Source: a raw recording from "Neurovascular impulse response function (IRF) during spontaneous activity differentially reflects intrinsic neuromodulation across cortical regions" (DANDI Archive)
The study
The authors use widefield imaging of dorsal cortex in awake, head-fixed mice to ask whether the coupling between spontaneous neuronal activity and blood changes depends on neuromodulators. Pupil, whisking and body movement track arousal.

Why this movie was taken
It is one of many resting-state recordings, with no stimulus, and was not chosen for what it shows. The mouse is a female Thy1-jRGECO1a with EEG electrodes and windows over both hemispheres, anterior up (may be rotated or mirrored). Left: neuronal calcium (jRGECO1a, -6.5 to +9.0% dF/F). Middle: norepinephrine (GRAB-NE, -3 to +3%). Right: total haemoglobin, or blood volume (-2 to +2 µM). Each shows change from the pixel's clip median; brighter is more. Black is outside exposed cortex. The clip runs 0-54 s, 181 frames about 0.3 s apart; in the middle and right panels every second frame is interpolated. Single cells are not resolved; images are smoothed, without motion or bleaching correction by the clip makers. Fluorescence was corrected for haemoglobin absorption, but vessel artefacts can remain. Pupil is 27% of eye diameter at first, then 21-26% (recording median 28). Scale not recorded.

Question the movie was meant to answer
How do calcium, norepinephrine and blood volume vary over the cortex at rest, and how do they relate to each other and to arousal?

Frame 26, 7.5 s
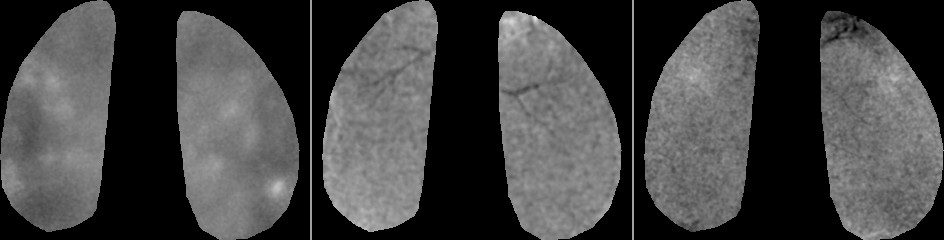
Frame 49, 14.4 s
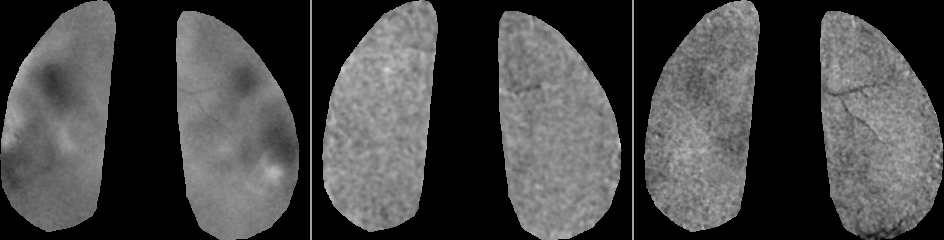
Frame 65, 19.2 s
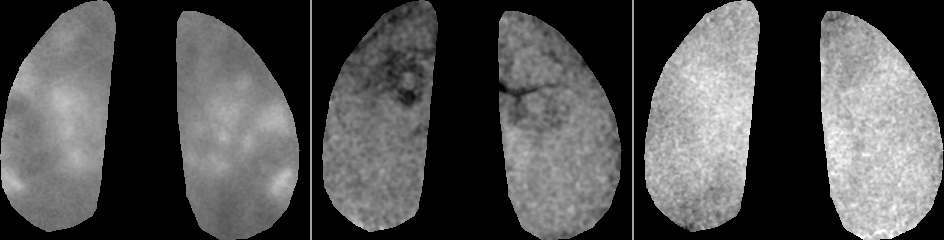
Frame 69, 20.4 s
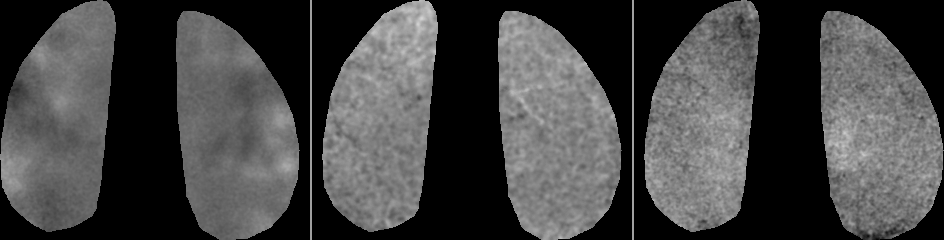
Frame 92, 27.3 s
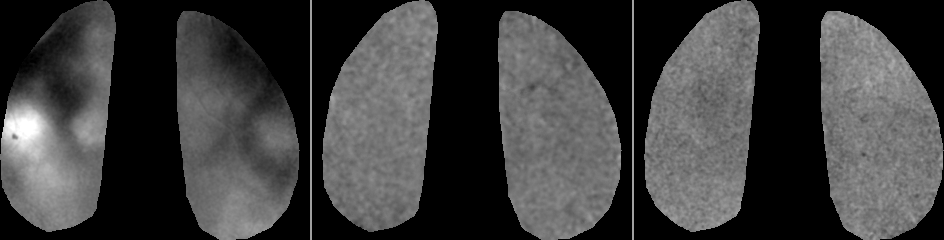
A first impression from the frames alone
A compact fixed anterior domain switches on and off as a unit, apart from its neighbours. Seen: in the close-ups the same small oval is an isolated dark island at 1.5, 13.8, 14.4, 21.6, 32.4, 39.9, 43.2 and 52.5 s. It is an isolated active spot at 3.0, 7.5, 36.0 and 54.0 s. Its approximate mirror site is dark at 13.8, 14.4, 32.1, 52.2 and 52.5 s and active at 50.7 s. My notes absorbed it into 'anterolateral patches', yet it often has the opposite sign to the rim beside it, for example at 32.4 s. Established: mouse dorsal cortex has sharply bounded body-part maps. Inference: this may be one functional module, possibly forelimb sensorimotor cortex, with its own thalamic drive or inhibition. If so, averaging it with the rim would hide a separate network and could distort the reported mirroring and neurovascular coupling.

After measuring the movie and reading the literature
A small, fixed, two-sided patch of mouse cortex
A small patch near the front outer edge of the mouse cortex, with a twin on the other side, kept its place in all three two-sided recordings checked (two mice), and is most likely one body-part area, perhaps mouth or forelimb, made visible by spontaneous activity.

The first reader saw a small oval behind the anterolateral rim, sometimes a dark island and sometimes bright, and proposed a single functional module. Three needed tests could not be run: a stimulation map, atlas registration, and baseline fluorescence. Two others came out against the wider claim. The core almost never opposes its whole surrounding ring (1 of 73 and 2 of 80 active frames), and pooling it with the surround did not worsen prediction of blood volume at 4 of 6 sites.

What is seen is narrower but solid. All 18 listed site-times have the stated sign relative to local surroundings. The left and right spots are the two places where activity differs most from its surroundings. Event centres scatter little more than 1 px, against about 8 px elsewhere. After removal of the surround, 95-96% of the variance in the core is one signal, and ICA without an atlas recovers it.

The bilateral pair appears in 3 of 3 two-sided movies, from 2 mice. A one-sided mouse has a comparable component; another does not. In the second two-sided mouse the spot is weaker: the surround explains 81-84% and residuals stay below the control maximum.

Several measurements limit the reading. The spot correlates with the rim at 0.57-0.65, opposing it in 10-18% of active frames, and its left-right match is ordinary. Whether it switches or grades is undecided: amplitudes are skewed, two Gaussians fit better than one, yet only one density peak appears on the left. A later local blood-volume rise, as neural activity should produce, is significant on the right in 3 of 3 two-sided movies but on the left in none. Artery branches end near the spots, but the spot is round, about 17 px wide, and recurs with different vessels.

Median subtraction defines 'dark', and every third frame is kept, so fast switching may be missed; neither could readily create a fixed two-sided site.

The best reading, by inference, is a body-part area of sensorimotor cortex. Its rough position lies between published tongue-jaw sensory and motor sites and near the forelimb area, so identity stays open. Its drive, thalamic or inhibitory, is untested.

The record mentions no such domain, and the paper was not found. LocaNMF, the nearest paper opened, already splits widefield activity into local components, including mouth and upper-limb areas; resting motifs are already used to mark areas. What remains new is a description of one site in this dataset.

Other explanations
1. Vessel or haemoglobin-correction artefact (about 6%). For: artery branches end near the spots; no significant local blood-volume response on the left, 0 of 3; small same-time norepinephrine correlations in other movies (right 0.21 in other5, left 0.22 in other3). Against: round and far wider than a vessel; in the main movie lag-0 r is -0.08/0.17 with blood volume and -0.05/-0.01 with norepinephrine; recurs in a mouse with different vessels.
2. Expression hot spot amplifying regional activity (about 6%). For: surround explains 69-84% over three movies; the core almost never opposes its whole ring. Against: removing the surround with free gain leaves residuals well above typical controls and correlated between sides, 0.51-0.68. Baseline images were unavailable, so a contribution to amplitude is possible.
3. Motion (about 1%): no paired light-dark edge seen; local residual v accelerometer r -0.07 to 0.05, but only 2 s averages.
4. Clip-making: median subtraction, smoothing (0.8-1.5 px) and haemoglobin correction cannot easily make a 17 px bilateral site with its own time course, but median subtraction sets what counts as 'dark', my difference filter favours blobs near this size, and keeping every third frame can alias fast activity (about 1% as sole cause). The excerpt is not the cause of the location, which repeats in other clips.
5. Two-state switching rather than graded activity: undecided.

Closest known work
Nearest: PMC7179949 (LocaNMF; opened, passages): same - widefield calcium in mice splits into localized components within atlas areas, including mouth and upper-limb S1, with correlations across regions; differs - task data, atlas-seeded, no such spot described in passages read.
PMC8514445 (MesoNet; opened, passages): same - resting activity motifs used to mark areas; differs - at least six large motifs per brain, this site not described.
PMC6859494 (opened, passages): evoked tongue-jaw sensory area 3.8 mm lateral/0.0 mm and motor area 2.1-2.6 lateral/1.5-1.8 anterior; my rough position falls between; differs - stimulus-evoked.
PMC8285666 (opened, passages): orofacial cortex transiently decreases while other areas rise; differs - trained, whisker-evoked.
PMC5328594 and PMC4909937 (opened, passages): homotopic signals and seed maps from spontaneous activity; no such spot in passages read.
PMC6608481 (Vanni and Murphy 2014): tried, not in the open collection. Mohajerani 2013 and Vanni 2017: not opened, known from the citations in a check.
Left as new: only the description of this compact site's spontaneous dynamics in this dataset.

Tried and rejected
Pooling distorts coupling: not supported, 4 of 6 sites against. Truly opposite activity to the whole surround: 1 of 73 and 2 of 80 frames. Bistable switching: undecided, not rejected. Blood-volume response on both sides: right 3 of 3, left 0 of 3. Exceptional mirroring: main r=0.57 at the 81st percentile; the other two movies 0.77 and 0.70, top 5% and 9%. Body movement or whisking: no relation of local residual in the main movie, coarse test. Atlas identity: not possible without scale or bregma.

